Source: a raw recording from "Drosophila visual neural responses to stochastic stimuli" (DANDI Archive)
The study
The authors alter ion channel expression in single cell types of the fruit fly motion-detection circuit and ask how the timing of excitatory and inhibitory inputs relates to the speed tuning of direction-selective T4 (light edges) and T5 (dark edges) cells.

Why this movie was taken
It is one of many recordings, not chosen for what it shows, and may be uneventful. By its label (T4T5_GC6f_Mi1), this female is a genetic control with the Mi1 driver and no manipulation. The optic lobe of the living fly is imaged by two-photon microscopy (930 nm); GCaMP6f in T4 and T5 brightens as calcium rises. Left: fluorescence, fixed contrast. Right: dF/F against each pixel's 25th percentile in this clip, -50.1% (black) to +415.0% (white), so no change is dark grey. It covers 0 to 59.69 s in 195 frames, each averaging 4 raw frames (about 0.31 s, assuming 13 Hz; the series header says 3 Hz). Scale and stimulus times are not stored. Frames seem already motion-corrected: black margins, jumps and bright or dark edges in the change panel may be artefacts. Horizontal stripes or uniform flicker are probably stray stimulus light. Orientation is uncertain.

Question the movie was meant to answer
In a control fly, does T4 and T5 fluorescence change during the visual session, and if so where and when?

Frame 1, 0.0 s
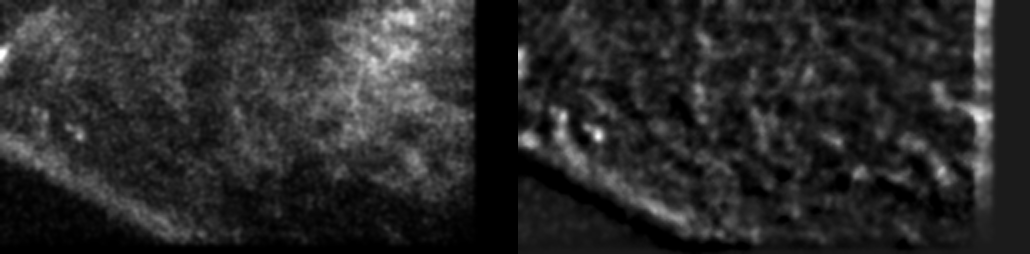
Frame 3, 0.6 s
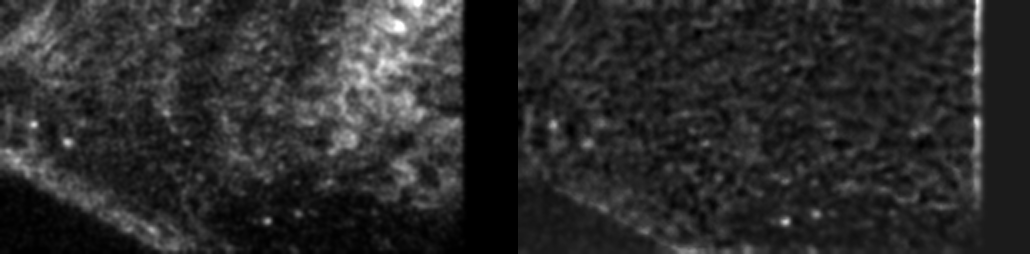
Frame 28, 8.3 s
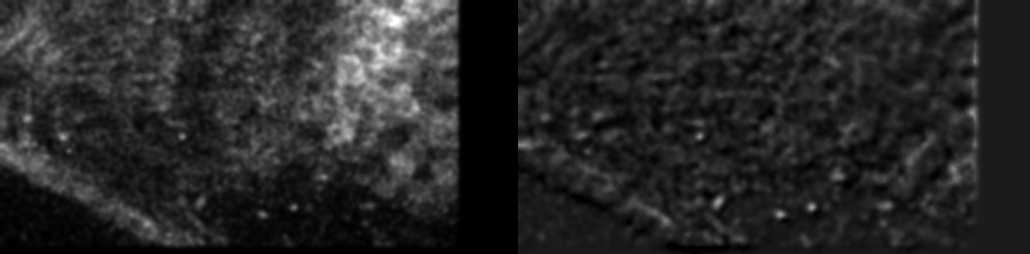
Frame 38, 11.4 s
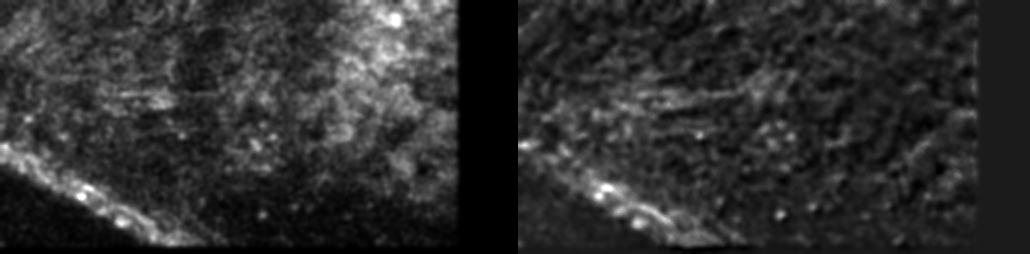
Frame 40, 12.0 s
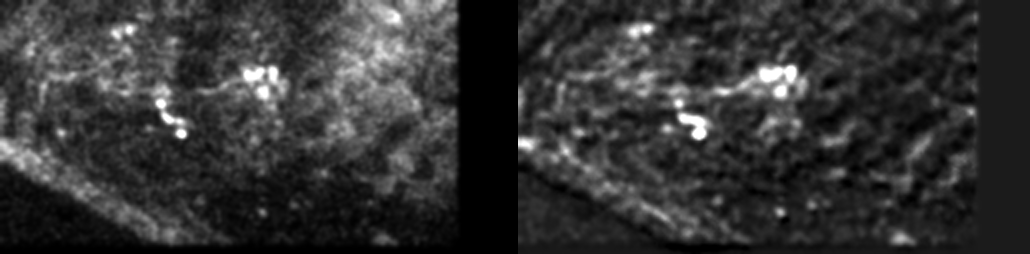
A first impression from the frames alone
The brain may shift the same way whenever T4 and T5 respond. Seen: the border shows a dark outer edge, or abruptly loses its bright rim, close to every response: 12.0, 23.7, 34.5-35.4, 47.1 and 58.8-59.1 s. Between responses the rim is often bright, a sign of the opposite displacement (6.8, 22.2, 37.8-45.8, 51.1-57.8 s). Extending the roughly 12 s rhythm backwards predicts an event shortly before the clip, and frame 1 shows the same dark edge. Inference: the moving edge may trigger a postural or optomotor effort that moves the brain. Alternatively, bright responding beads or stray light may bias the motion correction. The notes treat each shift as incidental. If it is locked to the stimulus, it becomes a systematic confound for response amplitude.

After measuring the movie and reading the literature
Motion correction likely shifts frames during responses
The picture jumps when the fly's motion-detecting neurons respond, but in four of the five responses in this movie the black edge of the frame jumps equally, which points to the motion-correction step rather than the brain.

The decisive tests cannot be run: uncorrected frames, depth and body video are missing, and a simulation of response-biased registration failed. What follows locates the movement, not its cause.

The picture does shift when T4 and T5 respond. With responses clipped, separate zones give the same rigid displacement, reaching about 2-3.5 native pixels upward near 12, 24, 35, 47 and 59 s. With responses redefined on realigned frames, mean displacement is upward in 5 of 5 (p = 0.011, uncorrected); sideways it is not significant (p = 0.111). "The same way whenever they respond" is still too strong. Sideways direction changes sign, frame 192 goes at least 6 pixels down, and only 15 of 39 large excursions lie near responses. The rim is an unreliable guide, because the border itself brightens in 3 of 5 responses and the change panel is relative to a percentile baseline.

The frame edge says where the movement arises. A brain that moved would leave the edge fixed if uncorrected, or the tissue fixed if corrected. In 4 of 5 responses, 16 of 16 frames, edge and tissue move vertically together within 1.5 pixels. Sideways the slope is 1.06 after slow drift is removed, but 0.71 before. The fifth response agrees only about halfway. Of 39 large excursions, 36 agree in sign, 30 reach half the shift and 19 match within 1.5 pixels; four frames at 6.5-7.4 s show no edge change and could be real movement. I put imposed-by-registration at about 0.8.

Another control, rec_15983302, shows it clearly: 2 of 3 responses, up to 3.6 pixels, with the edge following. rec_15982846 leans down in 4 of 5; rec_15982882 and rec_15982169 shift under half a pixel, near the limit of the estimate; rec_15982905 gave no usable window. Edges were fully measurable in only 3 of 6 movies, and none gave a contrasting case.

Preparation matters. Recentring touched 10 raw frames in the main movie and may explain a few jumps, but none in rec_15983302. Averaging four raw frames hides brief twitches, and the excerpt cuts off the fifth response.

The cause remains open: responding neurites, stray light (raised about 10-24.5 and 34-48 s) or a poor template. Lit plateaus show no consistent offset. Frame 1 looks like start-up settling.

The source paper was unreadable. The nearest paper opened, PMC12247554, describes activity-biased motion estimates in fMRI; only the instance here would be new. The practical lesson is to re-register before measuring amplitudes in these clips.

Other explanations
1. Lateral brain movement from a postural or optomotor effort: about 0.1. For: timing, the fifth response's unexplained half, and four frames at 6.5-7.4 s (not at a response). Against: edge follows tissue in 4 of 5 responses; direction differs between events and flies. Depth movement and twitches shorter than a 0.3 s frame are untested.
The next three are causes within the registration explanation:
2. Responding neurites steer it: about 0.35. For: nominal association in 4 of 6 movies (p < 0.03), direction differing by fly. Against: simulated registrations did not reproduce it; 24 of 39 large shifts are away from responses.
3. Stray stimulus light: about 0.1. For: outside light is raised about 10-24.5 and 34-48 s and responses sit at its transitions. Against: no persistent offset in lit plateaus in rec_15983302 (dy 0.18 lit, 0.18 dark).
4. Generally poor template match, partly coinciding: about 0.35. For: fixed ~27 px margin, start-up settling, many off-response jumps. Against: rec_15983302 is quiet except mainly at two responses.
5. Preparation of the clip: about 0.1 for part of main, low for the whole. Moving back frames over 8 px touched 10 of 780 raw frames in main (12 in rec_15982846), which could account for a few of its jumps, but none in rec_15983302.

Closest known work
NEAREST, PMC12247554 (opened, passages): resting-state global activity biases fMRI motion estimates; cites Freire & Mangin 2001 and Freire et al. 2002 for task-evoked activation doing the same. Same: apparent motion correlated with activity and arising in registration. Different: fMRI; here two-photon GCaMP, several pixels, cause unproved. What is left as new: only the instance in this dataset.
PMC9651947 (opened, passages): fly optic glomeruli registered on myr::tdTomato, also used to exclude motion artefacts. Different: no activity-driven registration error in the passages read.
PMC8371135 (opened, passages): fly motion-pathway imaging registered by cross-correlation or RASL. Different: no response-locked error in the passages read.
PMC9088923 (opened, passages): two-photon motion correction; motion distorts calcium traces. Different: correction as remedy.
PMC9142688, PMC6305597 (not opened; abstracts in search results only): registration methods.

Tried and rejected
- Rim brightness as a motion measure: rejected; the border itself responds.
- Integrated-darkness margin (x): r = 0.27, contaminated by tissue brightness; replaced by a half-level edge.
- Simulated registration of stabilised frames (cross-correlation, phase, zero-padded; full or clipped): at most 0.17 px per event in main and wrong sign in rec_15983302, partly leftover misalignment. Counts against response-driven bias, but algorithm and template are unknown.
- Landmark spot: failed in main (jumped between spots); in rec_15983302 r = 0.93 (dy), 0.89 (dx).
- Unaligned response windows: replaced by realigned ones because misalignment inflates the index. This changed my earlier statement that rec_15982882 shows no locked shift.
- Edge test as a negative control in rec_15982169 and rec_15982882: no usable edge, so no movie showed the edge moving with tissue still. In rec_15982905 only 60 frames were usable (left, slope 0.70, r = 0.51).
- A predicted event before frame 1: not supported (start-up settling, dark level).
- Shifts below about 0.5 px could be estimator bias from changing brightness.

